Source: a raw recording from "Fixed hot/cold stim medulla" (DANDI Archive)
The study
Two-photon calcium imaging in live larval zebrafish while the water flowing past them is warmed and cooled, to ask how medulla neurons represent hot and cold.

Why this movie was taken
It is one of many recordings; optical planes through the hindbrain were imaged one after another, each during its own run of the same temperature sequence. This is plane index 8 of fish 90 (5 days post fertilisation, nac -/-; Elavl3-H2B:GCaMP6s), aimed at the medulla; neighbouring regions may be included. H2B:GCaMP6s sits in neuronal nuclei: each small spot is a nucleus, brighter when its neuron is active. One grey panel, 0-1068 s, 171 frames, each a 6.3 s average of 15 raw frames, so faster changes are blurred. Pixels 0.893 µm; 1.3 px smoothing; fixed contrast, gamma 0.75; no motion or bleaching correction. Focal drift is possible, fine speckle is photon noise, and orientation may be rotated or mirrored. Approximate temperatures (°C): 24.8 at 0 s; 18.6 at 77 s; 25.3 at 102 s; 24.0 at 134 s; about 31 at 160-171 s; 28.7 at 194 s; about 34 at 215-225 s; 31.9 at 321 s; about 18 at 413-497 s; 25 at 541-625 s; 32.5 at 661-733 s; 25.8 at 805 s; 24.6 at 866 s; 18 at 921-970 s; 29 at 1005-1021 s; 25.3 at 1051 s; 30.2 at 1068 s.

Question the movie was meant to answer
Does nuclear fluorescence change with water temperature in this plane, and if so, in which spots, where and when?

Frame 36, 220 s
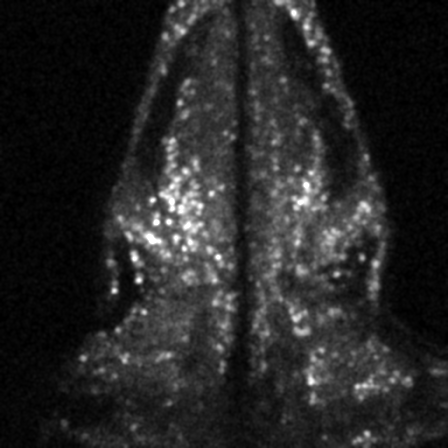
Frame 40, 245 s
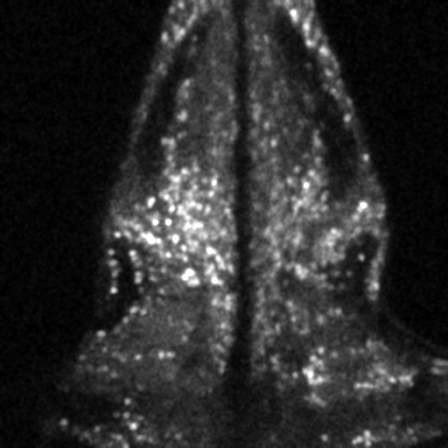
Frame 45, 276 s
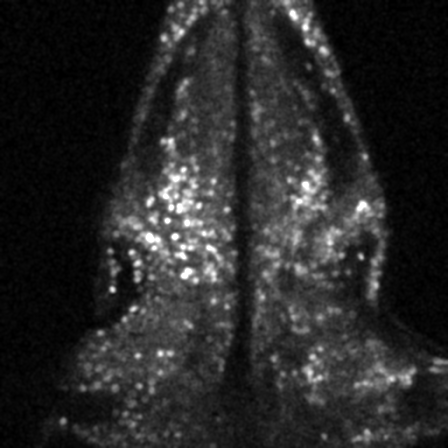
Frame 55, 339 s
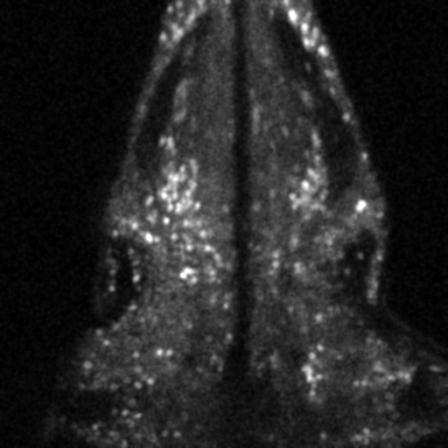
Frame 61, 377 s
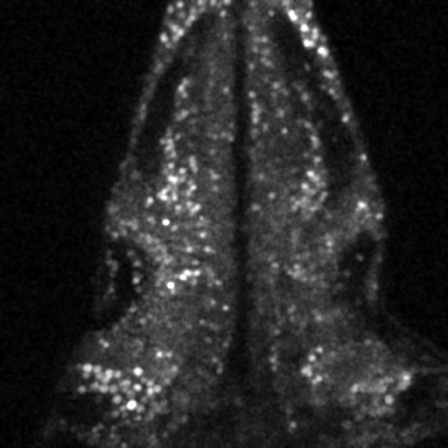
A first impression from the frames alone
Late-joining, late-leaving heat neurons that may store recent warmth. Seen: the paired cores come on at 157-170 s and 635-660 s, but this group grows only at 226-245 s and again from 704-716 s. It outlasts the cores in both coolings (fading by 421 s; dimming stepwise to grey by 873 s). The second build-up occurs while water is steady near 32.5 °C, so a fixed 34 °C threshold does not explain it. At 785 s a focal excursion hides the cores while this group stays bright. Established: nuclear GCaMP6s decays over seconds, too fast for lags of tens of seconds. Inference: slow recurrent integration, neuromodulation or a high-threshold cell type with slow adaptation.

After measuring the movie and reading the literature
A few hindbrain cells lag behind water temperature
In a baby zebrafish's hindbrain, three neighbouring neurons switch on tens of seconds after the nearby heat-responsive cells and stay on up to about a minute longer when the water cools, so their brightness seems to depend on recent as well as present warmth, though a drifting focus explains part of the picture almost as well in this movie.

The limits come first. The decisive tests, volumetric focus correction and warm steps of varied length, cannot be run on these recordings. In the main movie a model in which ordinary heat responses are seen through a drifting focus predicts the group almost as well as slow integration does.

What is seen: larval zebrafish hindbrain contains paired cores of heat-responsive neurons, and beside the left core a group of five nuclei. Three of the five come on later than the cores and go off later. Cores reach half-brightness at 170 and 653 s and fall at 377 and 804 s; the cleanest group nucleus rises at 201 and 704 s and falls at 402 and 861 s. With water steady at 32.4 °C the two strong nuclei rise from 0.26 to 0.90 while cores barely change. Near 25 °C they are four times brighter after warmth than before it, with the plane closely matching rest (0.84-0.88) and cores at rest level. The other two nuclei come on later still and fit poorly.

Could the recording have produced it? Averaging over 6.3 s cannot create lags of 25-60 s. Display clipping flattens the two brightest nuclei and blurs half-times. Uncorrected drift is the serious danger: it trails temperature by about a minute. Against it as the whole cause are the matched epoch above, a trio in another plane of this fish that is six times brighter at 24.7 °C than later at 29 °C with equal focus match, and one nucleus in a second fish where heat x focus predicts almost nothing (0.00/0.25 against 0.89/0.88).

A leaky average of temperature with a time constant near 60-130 s predicts the three nuclei across cycles at R2 0.79-0.95. A plain delay of about a minute comes close, and heat plus cooling rate nearly equals it in the second fish. Strict slow cells number 12 of 125 heat-responsive ROIs here, 7 of 66 in plane 4, 2 of 30 in the second fish, and 1 of 102 and 1 of 77 in deeper-index planes. The long after-effect appears in 8 of the 12 and 5 of the 7, but in none of the other four. Across cells, late onset and late offset coincide no more than chance, so no distinct class is shown.

History dependence is probable; integration is an inference; mechanism and behavioural role are untested. Zebrafish neurons consistent with temperature integration are already reported, as cited in PMC10310322. What may be new is the minute-long lag in hindbrain cells. No source paper was found.

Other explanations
1. HEAT RESPONSE SEEN THROUGH A DRIFTING FOCUS. The strongest rival in this movie (heat x focus 0.74-0.92), because drift is itself a slow filter of temperature. Against: at 848-867 s focus matches rest at 0.84-0.88 with the group about four times brighter. In plane 4, focus match is 0.81 both at 848-861 s (F 0.417, about 24.7 °C) and 1005-1018 s (F 0.064, about 29 °C). In fish 89 the model fails (0.00/0.25). Drift may still shape onset times; equal correlation does not prove equal depth. As whole cause: 15%.

2. PURE DELAY of 50-70 s. R2 0.69-0.89 in the two strong nuclei, plane 4 and fish 89, below the leaky average for each (0.79-0.97) but close; two heat cycles cannot settle it. 15%.

3. HEAT PLUS A COOLING-RATE RESPONSE. 0.29-0.84 in the group, 0.69/0.81 in plane 4; in fish 89 0.72/0.87, nearly equal to the leaky average (0.89/0.88). 10%.

4. SLOW BEHAVIOURAL OR AROUSAL STATE. No tail record; cannot be tested here. 10%.

5. FIXED THRESHOLD or FIXED HYSTERESIS. Threshold 0.08/0.29; hysteresis -0.30/0.61. 4% together.

6. SLOW INDICATOR or TISSUE-TEMPERATURE LAG. Neighbouring cores with the same indicator follow with about 20 s and darken by about 804 s. 4% (partly inference).

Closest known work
Nearest opened: PMC10310322 (eLife 2023, passages only). Same: larval zebrafish, nuclear GCaMP6s, two-photon, temperature-driven neurons; it cites Haesemeyer et al. 2019 for 'neurons whose activity is consistent with integration of temperature fluctuations' and reports heating and cooling clusters on longer timescales, enriched in forebrain. Differs: laser heat and a 10 s history window its authors say may be too short. Left as new: candidate lags of about a minute or more in hindbrain cells.

PMC12151342 (opened, passages): zebrafish thermosensory and mixed-selectivity neurons; behaviour and modelling, no slow hindbrain cells in the passages read.

PMC10611468 (opened, passages): review; transient and sustained cooling responses, no minute-scale integration in the passages read.

PMC8139836 (abstract only): sustained state in C. elegans thermotaxis through motor feedback; different animal and cause.

Haesemeyer 2018 and 2019 were not found by the searches.

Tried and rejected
- Instantaneous temperature, fixed hysteresis: rejected.
- Lateral drift alone: 0.47/0.71 for the group. Focus alone: 0.79/0.76 for (274,187), but 0.83/0.65 for (283,195) and 0.69/0.78 for (274,197), where it beats the leaky average.
- Heat x focus: NOT rejected in the main movie; rejected in fish 89, weaker in plane 4.
- Pure delay, heat plus cooling rate: weaker in most cells, not excluded.
- Discrete late-on/late-off class: not supported, 15 against 16 expected.
- Mirror partner on the right: no convincing cell.
- Outline width as depth gauge: brightness-dependent. Planes 12 and 13 as depth calibration: no usable scale.

